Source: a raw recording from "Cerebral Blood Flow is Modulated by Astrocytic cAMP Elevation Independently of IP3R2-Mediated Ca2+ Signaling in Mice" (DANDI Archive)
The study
Astrocytes wrap the brain's blood vessels. The authors ask whether raising astrocyte cAMP changes vessel diameter, and whether that needs calcium release through IP3R2. bPAC, a bacterial enzyme that makes cAMP under blue light, is expressed in mouse cortical astrocytes by AAV.

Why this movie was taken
It is one of many recordings of astrocyte cAMP, astrocyte calcium or labelled plasma, with control mice and other stimuli for comparison; it was not picked for what it shows. An awake male C57BL/6j bPAC mouse, 11 weeks, receives a 1 s blue-light pulse at 18.9 to 19.9 s; an even flash then is light leaking into the camera. Somatosensory cortex is seen from above with a one-photon macroscope. Left: Pink Flamindo fluorescence in astrocytes (brighter when cAMP rises); vessels are dark, single cells unresolved. Right: smoothed change from the first 18 s (mid-grey none, white brighter, black dimmer; ±17.6%). Each frame averages four raw frames (0.8 s); the clip covers 0 to 119.2 s of a longer recording. Motion and bleaching are uncorrected; blood volume also alters brightness. Scale not recorded; orientation may be rotated or mirrored.

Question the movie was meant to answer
Does the astrocyte cAMP signal change after the blue-light pulse, and if so where, when and for how long?

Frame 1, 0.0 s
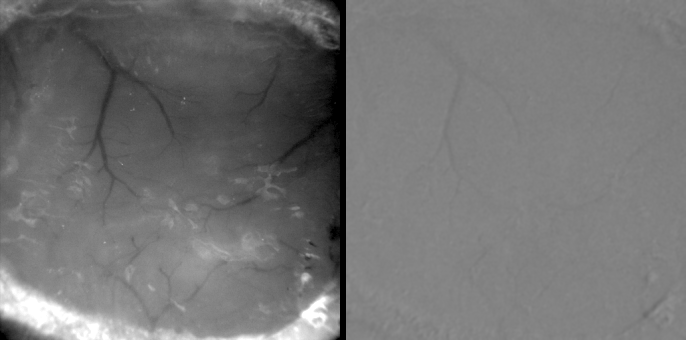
Astrocytes tile the somatosensory cortex and press their endfeet against its arterioles, capillaries and venules, so they sit between neurons and blood flow. Their cAMP is normally set by receptor-driven adenylyl cyclases and cleared by phosphodiesterases. Here the AAV adds bPAC, a cyclase that makes cAMP only under blue light, while Pink Flamindo in the astrocytes brightens as cAMP rises. The coming pulse will therefore test whether light alone raises astrocyte cAMP, how widely and for how long; in the wider study, that rise is the lever for asking whether astrocytes change vessel diameter.

For now the cortex is at rest, before any blue light. Pooled astrocyte fluorescence fills the tissue, and branching surface vessels stand out dark because haemoglobin absorbs light. Brightness differs between regions, which probably reflects uneven expression, illumination and overlying tissue rather than different cAMP levels. The change map is almost flat, so astrocyte cAMP is close to its baseline mean everywhere. The larger vessels are slightly dimmer than that mean, most likely from a little more blood in them at this moment or a small brain shift in the awake mouse, since a cAMP change should appear in the parenchyma between vessels.

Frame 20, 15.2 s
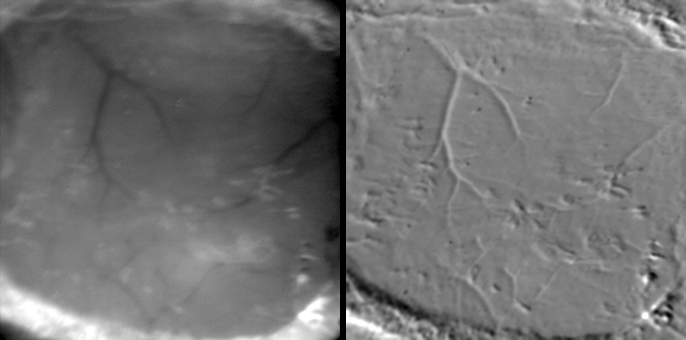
Astrocyte cAMP stays near baseline through the quiet part of this interval, as expected while bPAC is still in the dark. Until 12.8 s Pink Flamindo barely changes across the parenchyma, apart from a faint overall dimming that is probably bleaching.

At 15.2 s the awake mouse most likely moves, shifting the brain under the camera. The whole cortex blurs at once, and vessels and bright surface structures gain paired light and dark edges in the change map. Vessels look brighter because surrounding fluorescence smears into them, so this shows neither constriction nor endfoot cAMP, and any slight parenchymal brightening cannot be trusted either. In other work, movement and arousal release noradrenaline, which can engage astrocytes and alter blood flow, so this bout could affect the physiology just before the pulse.

This frame also falls within the baseline average, which may partly explain the slightly dim vessels I attributed earlier to blood or a small shift.

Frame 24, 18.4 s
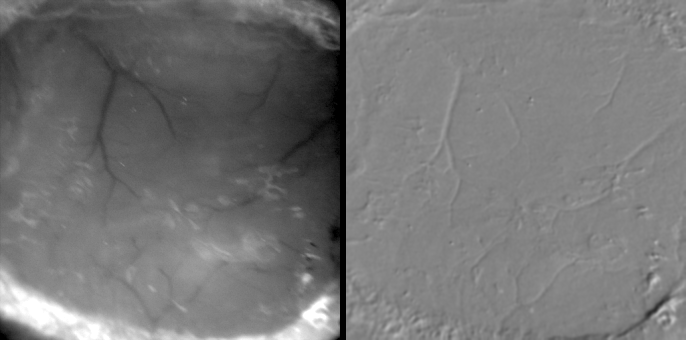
Astrocyte cAMP is still at baseline just before the pulse, and the movement bout leaves no detectable cAMP response over the next three seconds. By 16.0 s the cortex is back in focus and the parenchyma returns to an almost even, near-baseline level. The strong vessel signal at 15.2 s vanished within one frame, far faster than cAMP would be expected to build up and be cleared, which supports brain motion as its cause. Any noradrenaline released with the movement was therefore too weak, too slow or too local to register here.

The larger vessels stay slightly brighter than their baseline mean. A small residual shift probably explains much of this, because they carry faint paired edges, though slightly less blood is also possible; it does not establish constriction. At 18.4 s the cortex softens a little and the contrast along its margin reverses, so the brain has probably shifted again. No blue-light flash is evident yet, leaving a quiet but imperfectly still reference for the bPAC response.

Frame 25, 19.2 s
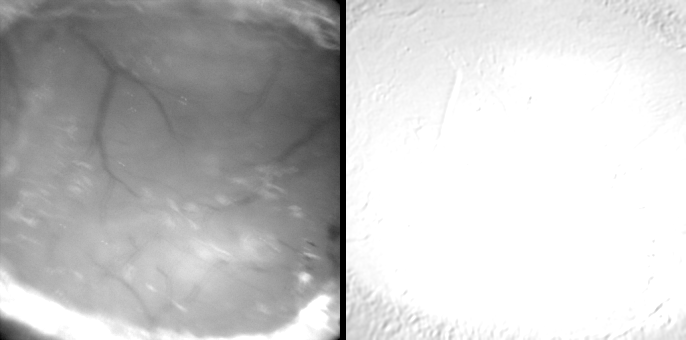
Blue light is now reaching the cortex, so bPAC in the astrocytes should be switching on: its flavin-binding domain absorbs the light and the attached cyclase starts turning ATP into cAMP. That step is inferred, because leaked light hides Pink Flamindo during the pulse. The whole field, dark vessels and tissue margin included, brightens within one frame, and the change map saturates across the central cortex, with a smaller rise toward the edges. A signal this abrupt and widespread is expected of leakage. The stronger centre may follow the light beam, so it does not map where cAMP rises.

The brain is also moving: bright surface structures are drawn into streaks and vessels blur. Softening had begun at 18.4 s, so movement may have preceded the light rather than been startled by it. Vessel diameter cannot be judged here. In other work, bPAC stays active for seconds after illumination, so a true cAMP rise should outlast the flash.

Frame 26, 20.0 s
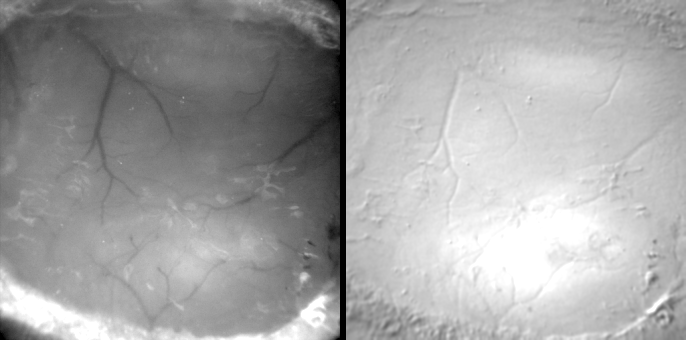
Astrocyte cAMP is probably now rising across the cortex, most strongly in one patch toward the lower margin. As the field-wide flash recedes, Pink Flamindo stays about 20% above baseline in the patch, beyond the range of the map. A band near the opposite margin and the parenchyma between them are also clearly raised, by roughly 12%. The patch has an irregular outline and weaker islands inside it, unlike the broad brightening during the pulse, so leaked light alone explains it poorly. This fits bPAC having made cAMP within about a second, faster than phosphodiesterases could clear it.

The patch overlaps tissue that was already bright, so the astrocytes there may carry more bPAC or sensor, or receive more blue light; the map cannot separate these. The frame may still include the tail of the pulse: in a control mouse the same pulse leaves a smooth lift of about 6% at this moment. The general rise here is larger than that, but some of it may still be leak.

The brain is sharper again, but paired edges along the vessels indicate residual displacement, so no diameter change can be inferred. Persistence after the light is the next test.

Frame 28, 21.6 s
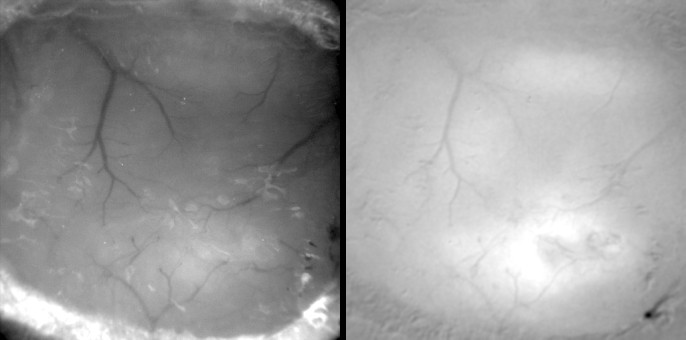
Astrocyte cAMP now appears raised across much of the cortex, because the Pink Flamindo increase outlasts the blue light by nearly two seconds. The patch toward the lower margin stays strongest at about 18% above baseline, while the opposite band becomes more distinct at about 12% and the parenchyma between them stays near 10%. In a control mouse given the same pulse the signal is back at baseline by 20.8 s, so neither leaked light nor a direct effect of blue light on the sensor readily explains this persistence. In cultured cells too, blue light alone barely changes Pink Flamindo (PMC5544736). Probably bPAC's slow dark recovery keeps cAMP synthesis ahead of phosphodiesterases.

The saturated core has shrunk to about a quarter of its area at 20.0 s, while tissue elsewhere loses only one or two points. That fits loss of the flash tail, although more blood or early cAMP decline could add to it; clipping hides the peak.

Vessels barely register at 20.8 s, then emerge as lines less bright than nearby tissue. Sharper focus is not the cause, since the brain is slightly softer than in the quiet baseline. Mostly the astrocytes around the vessels have brightened more than the light coming from over them; more blood or early dilation remains only possible.

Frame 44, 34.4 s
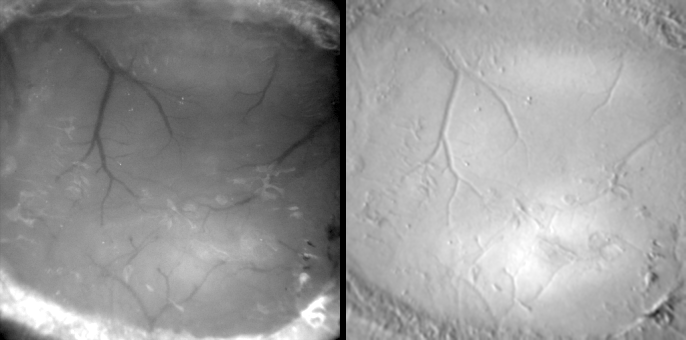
Astrocyte cAMP appears to hold a plateau until about 28 s, roughly eight seconds after the pulse, and only then begins to fall. Pink Flamindo in the patch stays near 18% above baseline from 21.6 to 28.0 s, with the parenchyma at 10 to 11%, and the saturated patch is slightly broader at 24.0 s than at 21.6 s. bPAC shuts off in the dark with a time constant of about 10 s in other cells (PMC8522238), so continuing synthesis can balance phosphodiesterases for this long.

At 28.8 s the whole cortex, weakly responding margin included, loses 1.5 to 2 points within one frame, and the saturated core collapses. A drop so sudden and even is probably more light-absorbing blood rather than cAMP clearance. It follows the apparent movement at 25.6 s by about three seconds, and in other work cortical arterioles dilate over a few seconds after running starts (PMC7556878). At 34.4 s the patch is still near 16%, nearly 15 s after the light. The patch and its weaker islands stay in place, suggesting fixed differences in expression or light rather than a spreading wave.

The movement also displaces the brain. Vessels change from darker to brighter lines with paired edges, which is not evidence of constriction.

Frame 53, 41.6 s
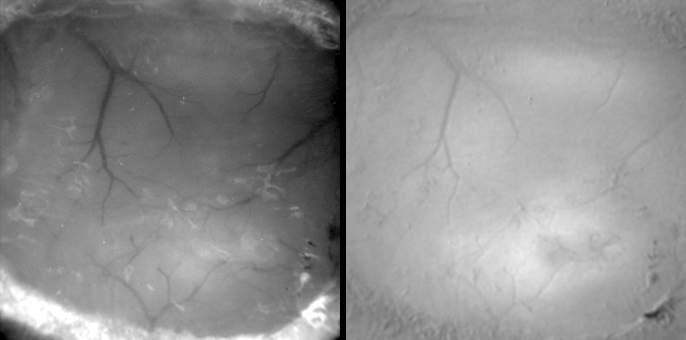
Astrocyte cAMP is still declining slowly, and remains raised nearly 22 s after the light. The Pink Flamindo patch loses its saturated core and fades from 34.4 to 41.6 s, while the opposite band and the parenchyma between them dim slightly but stay above baseline. With bPAC probably largely back in its dark state (in other work it deactivates over roughly ten to twenty seconds), the remaining signal likely reflects slow phosphodiesterase clearance, with sensor unbinding and bleaching also shaping the fall. The patch and its weaker islands keep their positions, so there is still no sign of cAMP spreading between astrocytes.

Between 38.4 and 39.2 s the brain shifts back toward its baseline position: paired edges fade across the field and vessels switch from brighter to darker than nearby tissue within one frame. That supports displacement, not constriction, as the cause of the bright vessels. Their relative darkness now need not mean dilation, since the surrounding astrocytes are still brightened.

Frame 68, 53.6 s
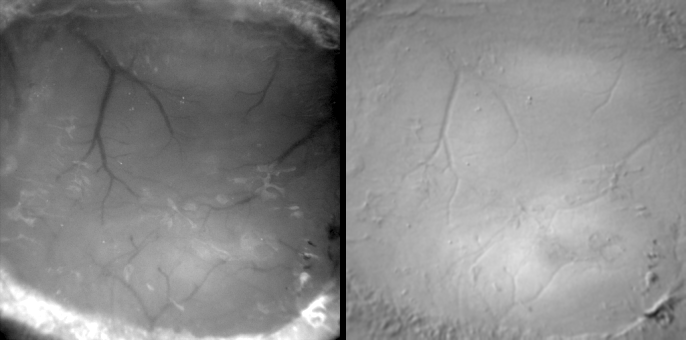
Astrocytes are still clearing the cAMP made after the pulse. The Pink Flamindo patch fades gradually between 41.6 and 53.6 s, from about 13% to 11% above baseline, and stays clearly raised nearly 34 s after the light. The opposite band is now only slightly brighter than the parenchyma toward the middle, which has also dimmed while staying about 5% above baseline. This outlasts the expected active lifetime of bPAC, so it probably reflects slow phosphodiesterase clearance, perhaps with a little residual cyclase activity. Bleaching would make the fall look faster than the true cAMP decline. Light-induced brightening of the sensor itself is an unlikely cause, because a control mouse given the same pulse shows no lasting rise. The patch fades in place, again without a travelling front.

The brain shifts again around 43.2 to 45.6 s, when vessels flip from darker to brighter lines. They then settle into paired light and dark edges, still matching displacement. No lasting dilation or constriction can be separated from this movement.

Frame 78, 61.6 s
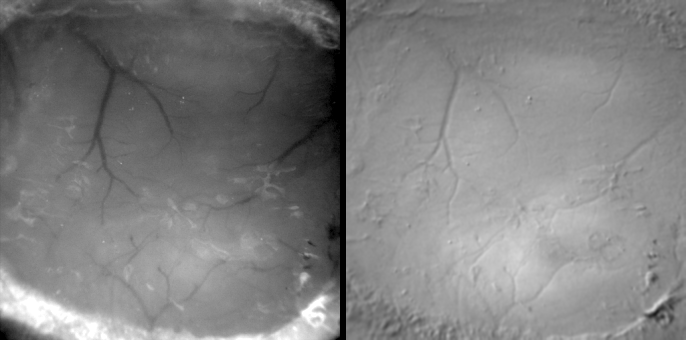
Astrocytes in the patch toward the lower margin still hold raised cAMP nearly 42 s after the light, and the decline shows no sign of slowing. From 53.6 to 61.6 s the Pink Flamindo patch falls from about 11% to 9% above baseline in place. The opposite band drops to about 4%, no longer above the parenchyma between it and the patch. Continuing phosphodiesterase clearance, with little bPAC activity left, probably explains part of this.

The dimming also reaches weakly responding tissue near the margins. Clearance alone should lower the signal most where it rose most, so another loss is shared by the whole field. Much of it comes in two sudden steps, at 56.0 and 61.6 s, when the larger vessels darken as well; more light-absorbing blood probably explains these, because bleaching is gradual. The true cAMP level may therefore be a little higher than the fluorescence suggests.

The brain stays fairly still, and vessels keep their paired light and dark edges. The larger vessels lighten again between the two dips, so these fluctuations do not establish a lasting change in diameter.

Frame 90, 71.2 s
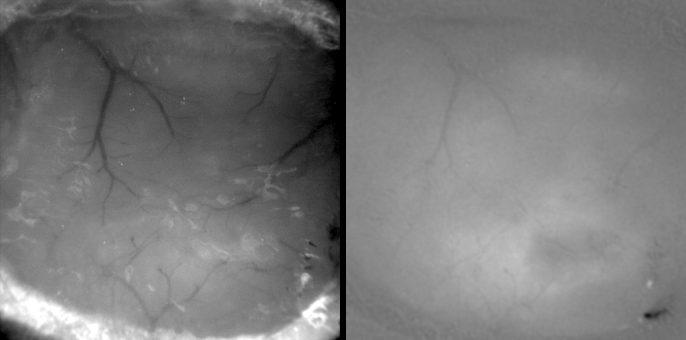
Astrocytes in the patch toward the lower margin still appear to hold extra cAMP about 51 s after the light, and the fall continues at much the same rate. Between 61.6 and 71.2 s the Pink Flamindo patch drops from about 9% to 7% above baseline, while the opposite band has merged with the parenchyma between them at 2 to 3%. This fits continued phosphodiesterase clearance, although tissue near the margins dims too, so a shared loss probably still contributes.

Between 63.2 and 64.8 s the brain returns close to its baseline position and the paired edges along the vessels vanish. The patch and its weaker island survive this shift unchanged, so displacement did not create them. The island overlies bright surface structures, whose unresponsive fluorescence could dilute the fractional change; its astrocytes need not make less cAMP.

Vessels, now better aligned, are nearly invisible at 64.8 s, darker at 68.0 s, fainter at 69.6 s and darker again at 71.2 s. The parenchyma dims and lightens by about a point in step with them, while the brain holds still. Blood content is therefore probably fluctuating over a few seconds, without sustained dilation or constriction.

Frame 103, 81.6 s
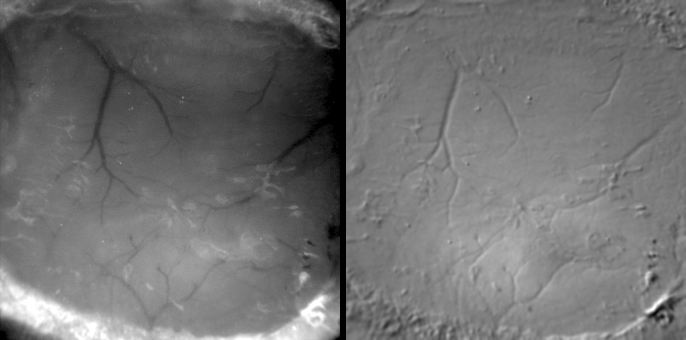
Astrocytes in the patch toward the lower margin still appear to hold extra cAMP about 62 s after the light, with Pink Flamindo about 4% above baseline against about 1% in the parenchyma nearby. From 71.2 to 74.4 s the patch barely changes. The opposite band has merged with parenchyma that is now near or slightly below baseline, where bleaching may hide any small remaining rise.

The mouse probably moves between 75.2 and 76.8 s: paired edges appear along vessels, surface structures and the tissue margin together, then weaken partly by 78.4 s and persist. The vessels' switch from faintly dark to bright lines again matches displacement, so constriction cannot be inferred.

The whole cortex lightens by one to two points by 78.4 s and then dims by about three points by 81.6 s, margin included. A swing so even and so quickly reversed is probably blood leaving and then filling the tissue. In other work, GFP that cannot sense cAMP also brightens by about 1% when mice start running (PMC12119086), and arterioles are dilated three to four seconds in (PMC7556878). No sustained parenchymal rise follows, so any noradrenaline released has no detectable effect on astrocyte cAMP over these five seconds.

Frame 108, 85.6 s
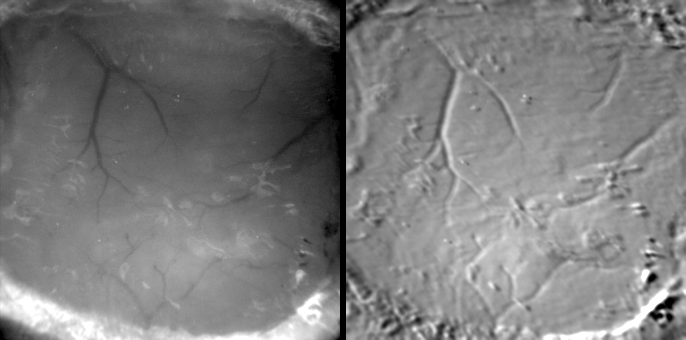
The cortex most likely loses a little light-absorbing blood over this interval, while its astrocytes show no clear new cAMP response. The parenchyma lightens by one to three points between 81.6 and 85.6 s, in weakly responding tissue as well as in the patch. The rise has begun by 83.2 s, before the brain moves, so displacement or focus cannot be its only cause. A movement-evoked cAMP rise would not be expected to start before the movement, and would have to keep building after the brain settles. The patch toward the lower margin stays about four points above nearby parenchyma some 66 s after the light, so phosphodiesterases have probably not yet removed all the extra cAMP; four seconds is too short to see that decline.

The mouse probably moves again at 84.0 s. The cortex softens, and by 84.8 s the surface vessels have shifted together and stay shifted, leaving strong paired edges along vessels, surface structures and tissue margin. The bright line along the largest vessel is therefore mainly tissue now lying where the vessel was, not constriction.

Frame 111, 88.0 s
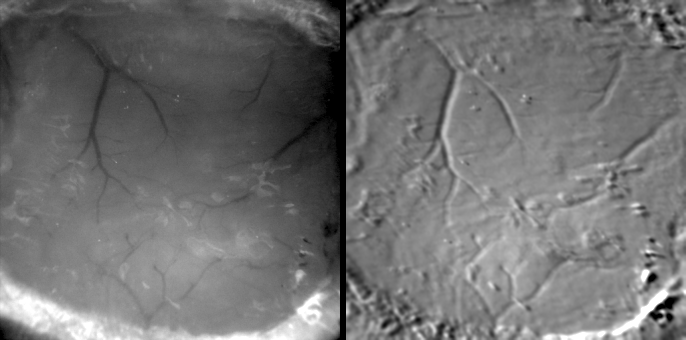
The cortex most likely takes on a little more blood after the movement, while its astrocytes show no new cAMP rise. From 86.4 to 88.0 s the parenchyma dims broadly by two to three points, in the patch and in weakly responding tissue alike, and the largest vessels look slightly darker, yet the paired edges along vessels and surface structures barely change. The brain is therefore holding its shifted position, and a brief change in light-absorbing blood fits better than displacement or focus. In other work, running dilates cortical arterioles within three to four seconds (PMC7556878), which would dim Pink Flamindo in this way. Without a direct blood measurement this remains a guess, and the displaced edges still prevent a diameter reading.

A movement-evoked cAMP rise should have kept building, but the signal falls instead. The patch toward the lower margin keeps its excess of nearly four points over nearby tissue about 68 s after the light, so the shared dimming should not be read as faster phosphodiesterase clearance.

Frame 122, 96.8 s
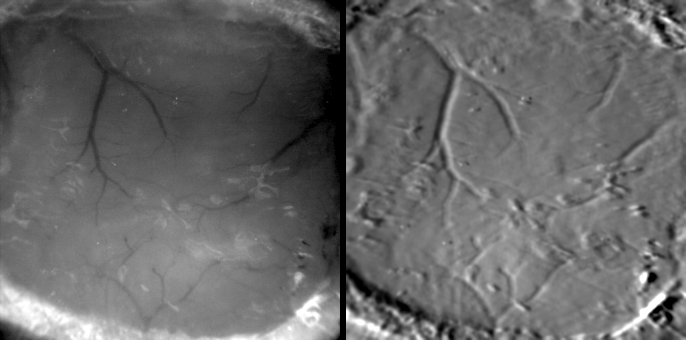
Astrocytes in the patch toward the lower margin keep a small remainder of extra cAMP, about 77 s after the light. Their Pink Flamindo signal is only about 2% above baseline by 96.8 s but still two to three points above neighbouring parenchyma, with no sustained rise, which fits phosphodiesterases having cleared most of what bPAC made. Much of the cortex outside the patch is now slightly below baseline. Since the early response there had already faded, this more likely reflects bleaching or extra light-absorbing blood than cAMP falling below its resting level.

Between 88.0 and 89.6 s the brain shifts in a new direction: a dark band appears along one side of the tissue margin, deepens by 91.2 s and persists, while the dark flank beside the largest vessel strengthens. That band is displacement, not local cAMP loss, and the bright vessel lines still do not show constriction. The parenchyma dims again by 89.6 s, lightens slightly to a peak around 94.4 s and dims by 96.8 s, in the patch and outside it together. Fluctuating blood volume is the likeliest cause of these shared swings.

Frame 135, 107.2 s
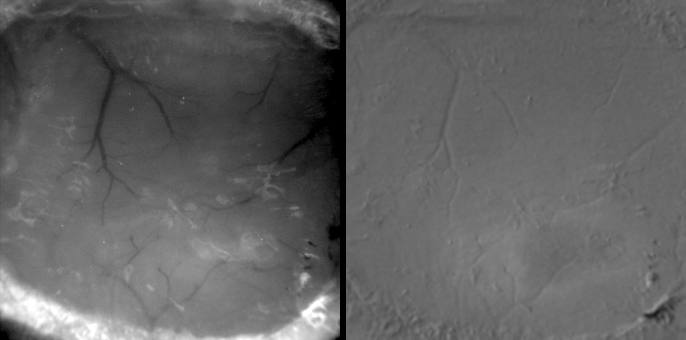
Astrocytes in the patch toward the lower margin still show a trace of extra Pink Flamindo signal about 87 s after the light. The brain returns close to its baseline position in steps, by 102.4 s and again by 107.2 s, and the dark margin band and bright vessel lines almost vanish, confirming that they came from displacement. The patch's faint excess survives realignment, so it may be the last cAMP still being cleared by phosphodiesterases. Because the excess is now mainly relative to dimmer neighbours, uneven bleaching could also contribute. A weaker island within it remains over the bright surface structures, where dilution or bleaching is likelier than local cAMP loss.

Most of the cortex is now below baseline. Gradual bleaching probably explains part of this, but the extra dimming between 105.6 and 107.2 s is too quick for bleaching alone, so more blood or a focus change is likely. The largest vessel shows only faint edges, with no obvious lasting dilation or constriction, although small changes could be missed.

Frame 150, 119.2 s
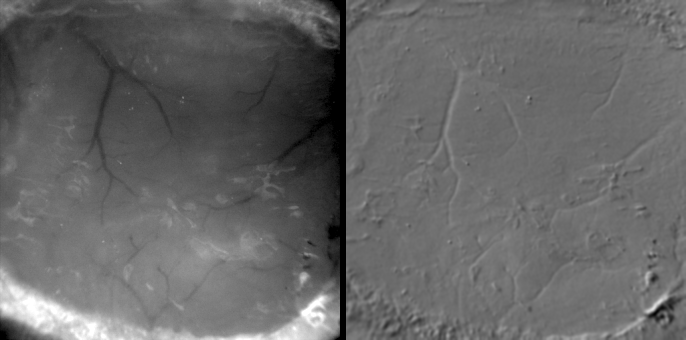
Astrocyte cAMP is now close to its resting level, as far as this signal can show, about 99 s after the light. Through 115.2 s the patch toward the lower margin persists only as a faint rim, about one point brighter than its neighbours, around a darker centre, while the whole cortex lies two to four points below baseline. Vessels almost vanish from the change map by then, so alignment is good and shows no clear lasting diameter change.

The dark centre extends beyond the bright surface structures and is still present at 119.2 s, though paired edges make it harder to see. It has the same outline in other recordings of this mouse, including one under anaesthesia, so it is a fixed property of that tissue, such as more bleaching or less responsive sensor, rather than passing blood or focus. The parenchyma lightens as the brain shifts from 116.8 s, restoring paired edges, so this is not evidence of new cAMP synthesis.

Overall, the movie fits a rapid, spatially uneven cAMP rise after the pulse. It holds for about eight seconds, has halved some 35 to 45 s after the light, and returns to baseline over 60 to 90 s. A control mouse given the same pulse shows only the flash, which argues against a direct light effect on the sensor.

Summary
Cortical astrocytes set cAMP by balancing cyclase synthesis against phosphodiesterase breakdown; here blue light should add synthesis through bPAC, and Pink Flamindo reports the result. From 0 to 18.4 s the signal stayed near baseline, apart from movement artefacts such as that at 15.2 s. At 19.2 s leaked light hid the sensor. By 20.0 s the signal was raised across the cortex, most in one patch toward the lower margin, and by 21.6 s it had clearly outlasted the light: about 18% in the patch, 12% in an opposite band and 10% between them. It held until about 28 s, then faded in place at a roughly steady rate, without a travelling front. It had halved by about 55 s in most of the cortex and 65 s in the patch. By 119.2 s the whole cortex was slightly below baseline. Probably bPAC switched off first and phosphodiesterases cleared the remainder. Shared swings of one to three points, such as those at 28.8, 78 to 82 and 86 to 88 s, were more likely blood than cAMP. Repeated brain shifts made vessels look brighter or darker, so no diameter change can be established.

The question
Yes: the fluorescence changes clearly after the pulse. It rises within about a second across the cortex, most in the lower patch, and holds for about eight seconds. The signal then declines, reaching baseline at about 80 to 97 s outside the patch and about 106 s within it. The pattern outlasts the flash, survives realignment at 64.8 s and recurs in another recording of this mouse. A control mouse given the same pulse shows only the flash, gone by 20.8 s, and other bPAC mice show a similar lasting rise. Attribution to astrocyte cAMP made by bPAC is therefore well supported, though one control recording is not a group. Bleaching (about 2% over the control recording) and blood volume blur the true end.

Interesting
1. The response stays strongest in the same patch, with a separate band early on (20.0 to 53.6 s). Cortex at one side receives about as much leaked light yet responds half as strongly, so uneven bPAC or sensor expression is more likely than light alone. Under anaesthesia with a longer pulse the patch stands out less, so expression may not be the whole story. Mapping bPAC and sensor expression, then moving a small light spot, would test this and whether cAMP spreads.

2. The decline is close to a straight line rather than a slowing tail, and outlasts bPAC's shut-off (time constant about 10 s in oocytes, PMC8522238) by tens of seconds. Phosphodiesterases working near saturation could explain it; so could sensor nonlinearity, or bleaching and blood added to an ordinary exponential. I am confident of the long duration, less of the shape or cause. Phosphodiesterase inhibitors, graded pulses and a cAMP-insensitive sensor would separate these.

3. Apparent movement bouts (15.2, 76.8 and 84.0 s) bring no sustained cAMP rise, only brief swings that look like blood. This agrees with other work in which air puffs gave no detectable astrocyte cAMP change and noradrenergic axons had to be driven for longer than 5 s (PMC6981284). Confidence is moderate because motion and blood mask small changes. Locomotion tracking, a noradrenaline sensor and a blood-volume channel would test it.

